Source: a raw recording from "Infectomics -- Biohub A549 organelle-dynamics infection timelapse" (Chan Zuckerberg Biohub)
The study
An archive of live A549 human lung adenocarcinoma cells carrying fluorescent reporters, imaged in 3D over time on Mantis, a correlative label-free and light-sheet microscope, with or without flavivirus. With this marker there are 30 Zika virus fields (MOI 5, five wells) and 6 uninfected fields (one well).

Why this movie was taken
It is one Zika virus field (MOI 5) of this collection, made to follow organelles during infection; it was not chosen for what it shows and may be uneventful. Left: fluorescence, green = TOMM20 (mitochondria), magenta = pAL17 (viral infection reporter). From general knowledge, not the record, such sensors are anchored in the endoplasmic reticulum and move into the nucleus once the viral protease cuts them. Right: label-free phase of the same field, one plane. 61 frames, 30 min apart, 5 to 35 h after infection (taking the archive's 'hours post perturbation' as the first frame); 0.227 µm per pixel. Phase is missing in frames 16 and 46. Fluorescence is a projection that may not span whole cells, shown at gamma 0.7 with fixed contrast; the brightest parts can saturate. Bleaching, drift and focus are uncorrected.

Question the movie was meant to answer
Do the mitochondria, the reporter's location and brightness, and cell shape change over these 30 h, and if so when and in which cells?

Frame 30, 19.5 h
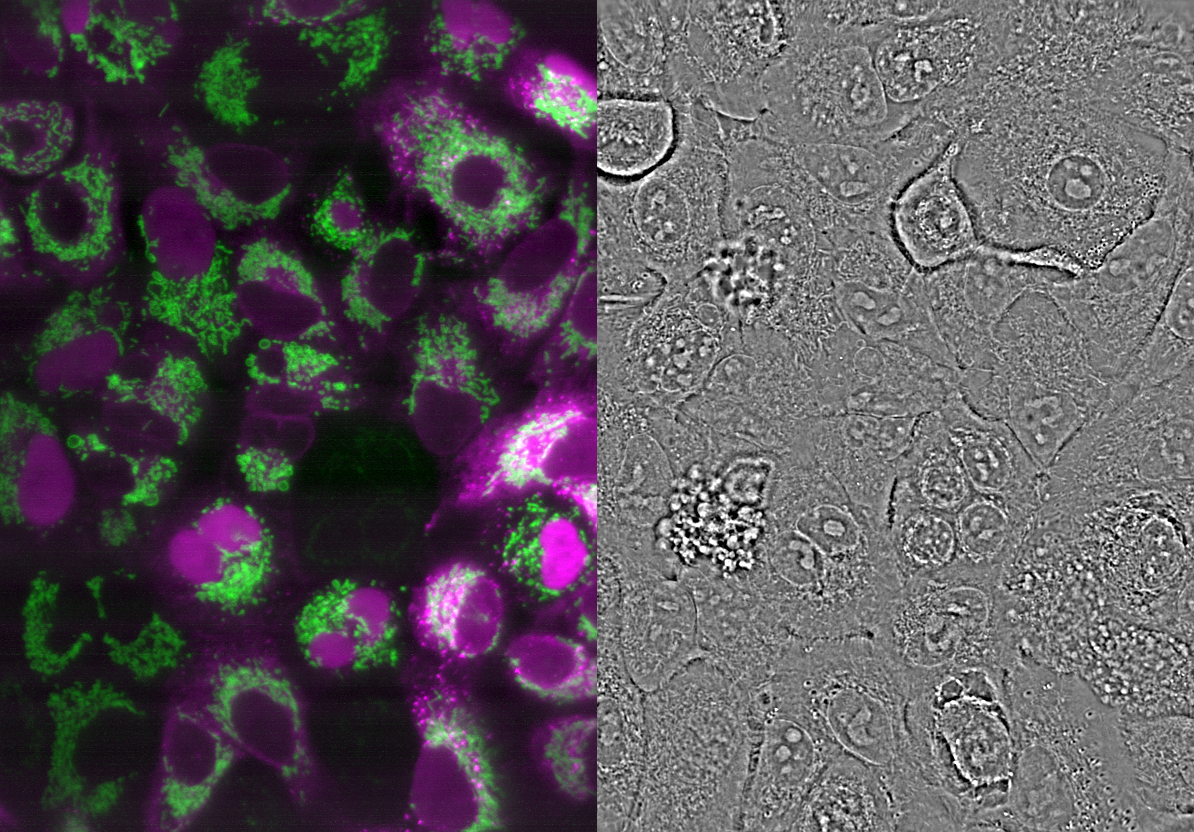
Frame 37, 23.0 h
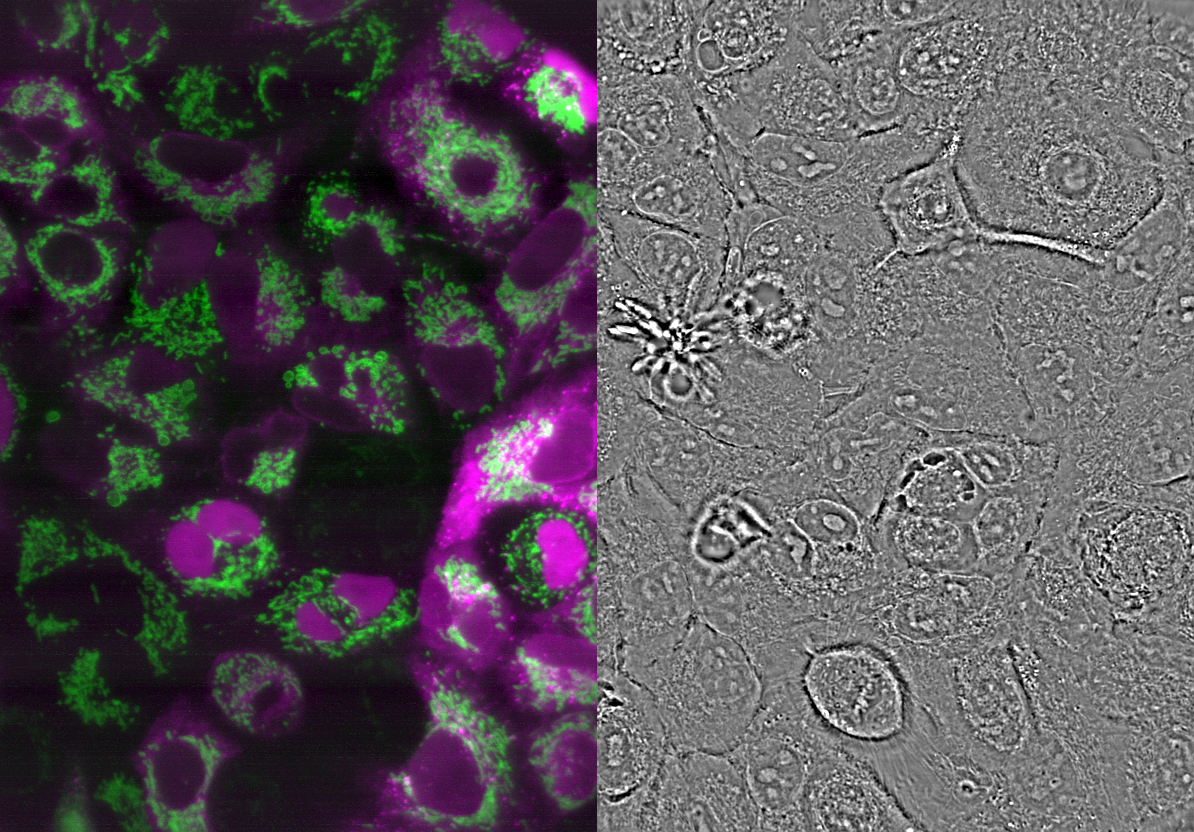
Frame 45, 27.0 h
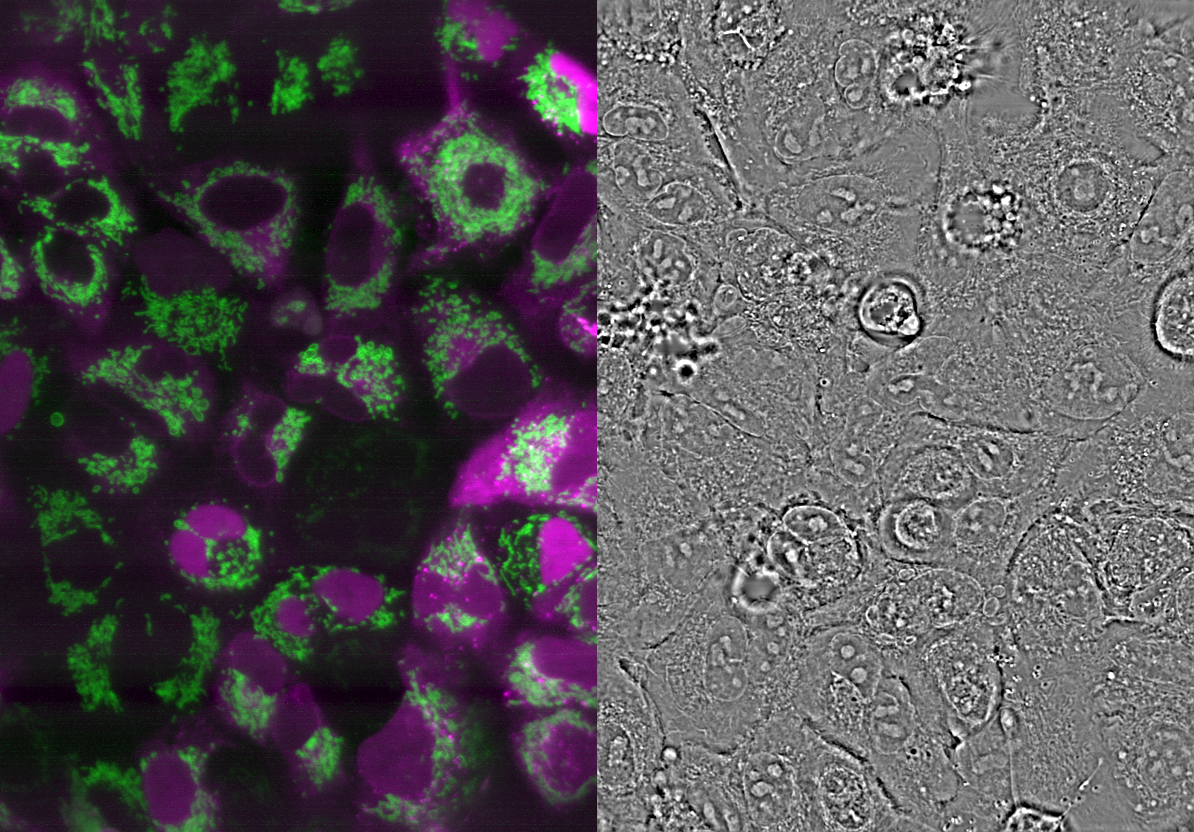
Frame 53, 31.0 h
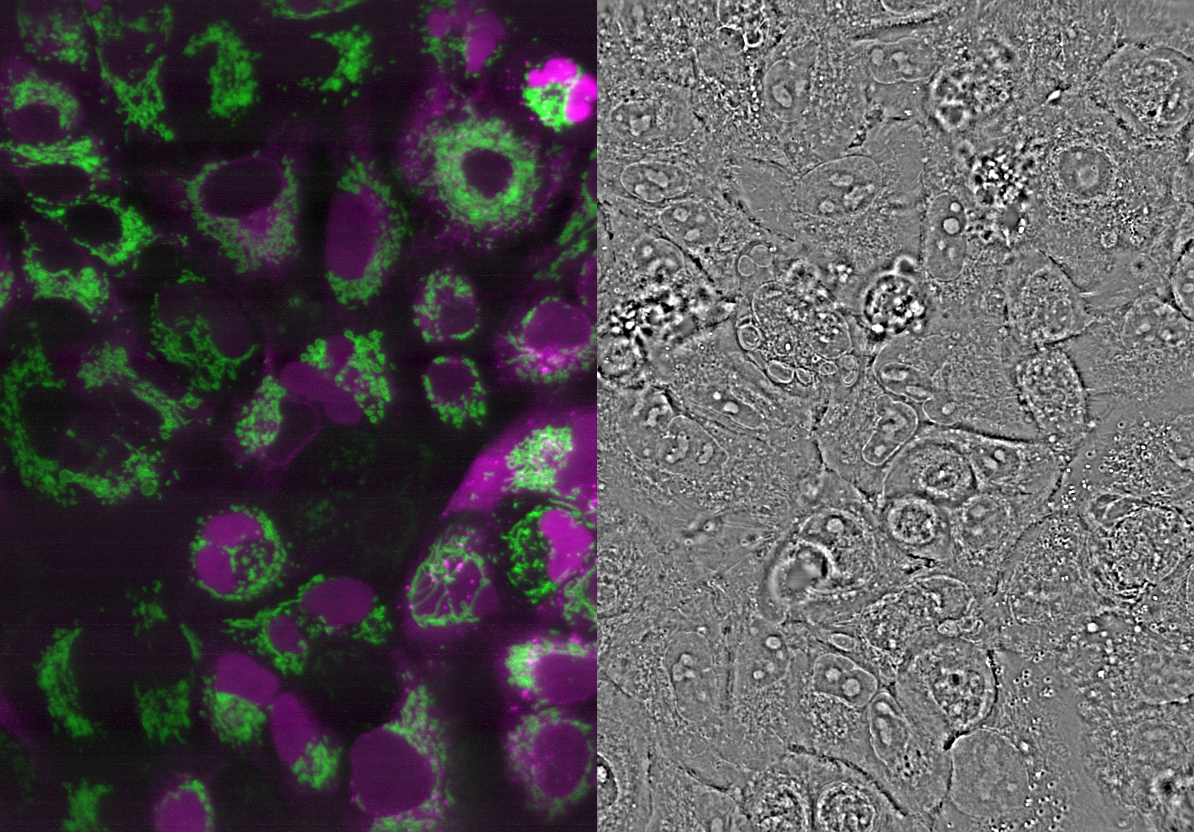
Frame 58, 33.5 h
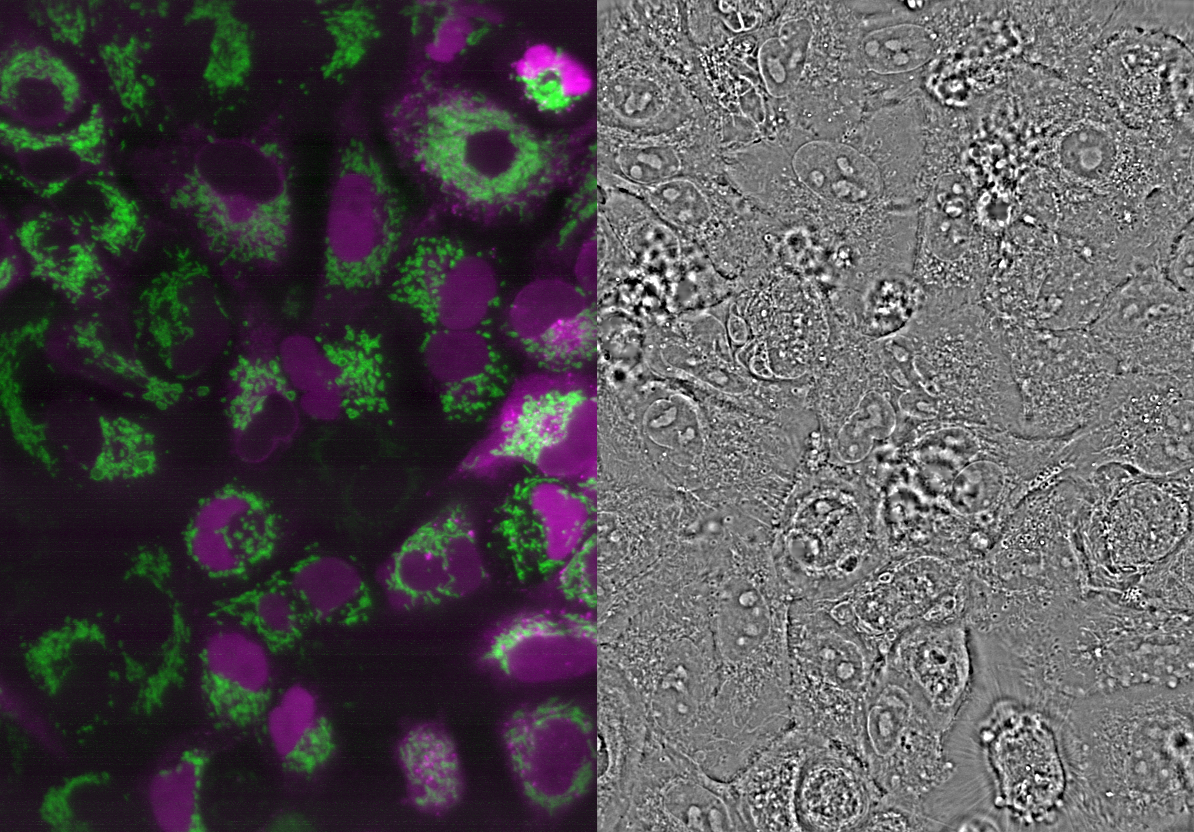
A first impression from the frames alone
Touching sisters part ways: one nucleus fills with pAL17, the other keeps only a dark interior with a reporter-lined rim. Frames: after the division both nuclei lie side by side, dim inside with a pAL17 rim. From about 28-29 h one fills and stays filled; its sister remains rim-only to 35 h. In the nearby binucleate cell, by contrast, two nuclei in one cytoplasm brighten together. The pair gives an internal control for age, lineage, focus and bleaching. Inference: separate cytoplasms limit protease activity to one sister, through unequal inheritance of replication sites, separate later infection or different innate responses. The filled nucleus is also the lobed one, so a leaky envelope is a rival explanation.

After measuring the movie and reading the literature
One sister cell shows infection, its twin doesn't
In 1 of 9 sister-cell pairs followed by eye in Zika-exposed cultures, one daughter's infection sensor moved into its nucleus about 11.5 hours after division while the touching sister's had not by the end of the film more than 6 hours later; in the other 8 pairs both sisters switched or neither did.

Three tests this claim needs could not be run: staining for viral protein or RNA, inspection of the 3D stack, and a systematic count of sister pairs. The partial count available runs against generality: 1 of 9 pairs disagrees lastingly.

The pair itself is real. A cell bordering the dark central region is in metaphase at 16.0 h, anaphase at 16.5 h and has two daughters by 17.0 h; phase then shows a boundary between them. For eleven hours both have dark nuclear interiors and a reporter-lined rim, although the upper cytoplasm is somewhat brighter and two early upper nuclear readings are raised. At 28.5 h they part. The upper nucleus rises from 79 to 181 on a linearised scale by 31.5 h while its cytoplasm falls from 309 to 84 by 35 h; nucleus/cytoplasm goes from 0.19 to 2.68. The lower sister goes from 0.25 to 0.23, though its cytoplasm also dims, from 201 to 151. These are hand-placed points and the cytoplasmic ones are noisy.

The likeliest reading is release of an ER-anchored, nucleus-seeking sensor, because rim and cytoplasmic pool vanish as all lobes and micronuclei brighten together. A published flavivirus sensor behaves this way and mock cells do not; that pAL17 is such a sensor is general knowledge, not in the record. A leaky envelope is a poorer rival: the unfilled sister is lobed too, and lobed nuclei in one uninfected cluster stay dark from about frame 13 to 61. Projection could hide signal above or below the slab, but a full rim around a dark interior over 30 or more frames makes that unlikely.

I followed eight other pairs by eye in four Zika fields, two in this movie and six elsewhere. In six both nuclei filled, about 1-2 h apart where timed. In two both stayed unfilled as far as followed. Agreement is therefore usual, as expected if infection is mostly acquired before division. Pairs were chosen for visibility, those in one field are not independent, and the film ends at 35 h, so the lower sister may simply be late.

The cause is untested. Unequal inheritance, infection of one sister after division, chance delay and different innate responses all predict these pixels. Nearest known work is the FlavER reporter with its per-cell timing (PMC9640912); what remains new is one traced discordant pair, for which I found no printed match in title and abstract searches. Scoring all pairs in the 30 Zika fields and staining discordant ones would decide.

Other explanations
1) Leaky envelope in the lobed nucleus: about 0.05. Against: lobed, multi-part nuclei in one uninfected cluster stay dark with rims from about frame 13 to 61 (earlier frames saturate at that gain); the dark sister is lobed too; a leak alone would not strip cytoplasm and rim. For: the filled cell has the more fragmented nucleus, and n = 1. Uninfected lobed nuclei were not counted.
2) Projection or focus effect: about 0.04. Against: the dark interior with full rim persists through 30+ frames and shapes. The stack was not available.
3) Dying upper cell: about 0.06. Against: organised mitochondria and intact nuclei to 35 h.
4) Within the protease reading, not separable here: (a) chance delay from a shared inherited infection, about 0.4; (b) infection after division, or of one sister only, about 0.35; (c) unequal inheritance of virus or replication sites, or different innate or sensor responses, about 0.25. These splits are judgement, not measurement.

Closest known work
Nearest opened: PMC9640912 (passages read). FlavER, an ER-anchored NLS reporter freed by flavivirus protease; DENV-infected U2OS cells show nuclear translocation from about 8 h with per-cell half-maximum times, mock cells do not. Same: sensor logic, single-cell timing, negative mock. Different: DENV, U2OS, no daughters in the passages matched. Left as new: one traced sister pair that disagrees for more than 6 h.
PMC5850402 (passages read): ZIKV protease-released NLS-GFP reporter in live cells; suggests studying mitosis; no daughter comparison in the passages matched.
PMC5671993 (abstract opening only): HSV-1 gene expression onset varies by over 3 h between cells; no sisters mentioned there.
PMC6039982 (abstract opening only): lineage correlations in A549 cells under a toxin; no virus.
Searches 18, 19, 25, 26, 33-36 and 39 returned no title or opening reporting sister-cell disagreement in a flavivirus reporter; they do not cover full texts.

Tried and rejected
Sister disagreement as a general pattern: not supported. Main bottom pair both fill, lag about 1-2 h; main right pair both fill soon after division at about 31 h (by eye); B2 pair both fill, lag about 2 h; A3 pair both fill, lag about 1 h; A4 pair dividing at frame 31 both fill, lag about 1 h by eye; A4 pair dividing at frame 15 both fill, lag not timed; one A3 pair (to frame 61) and one A4 pair (to about frame 44-50) both stay unfilled. Lags carry about 1 h uncertainty from frame sampling.
Leaky lobed envelope: disfavoured. Bleaching, drift, saturation: cannot move two touching nuclei in opposite directions. Mistaken lineage: rejected by frames 23-26. A touching filled and unfilled pair in A4 was not counted: its lineage was not seen.

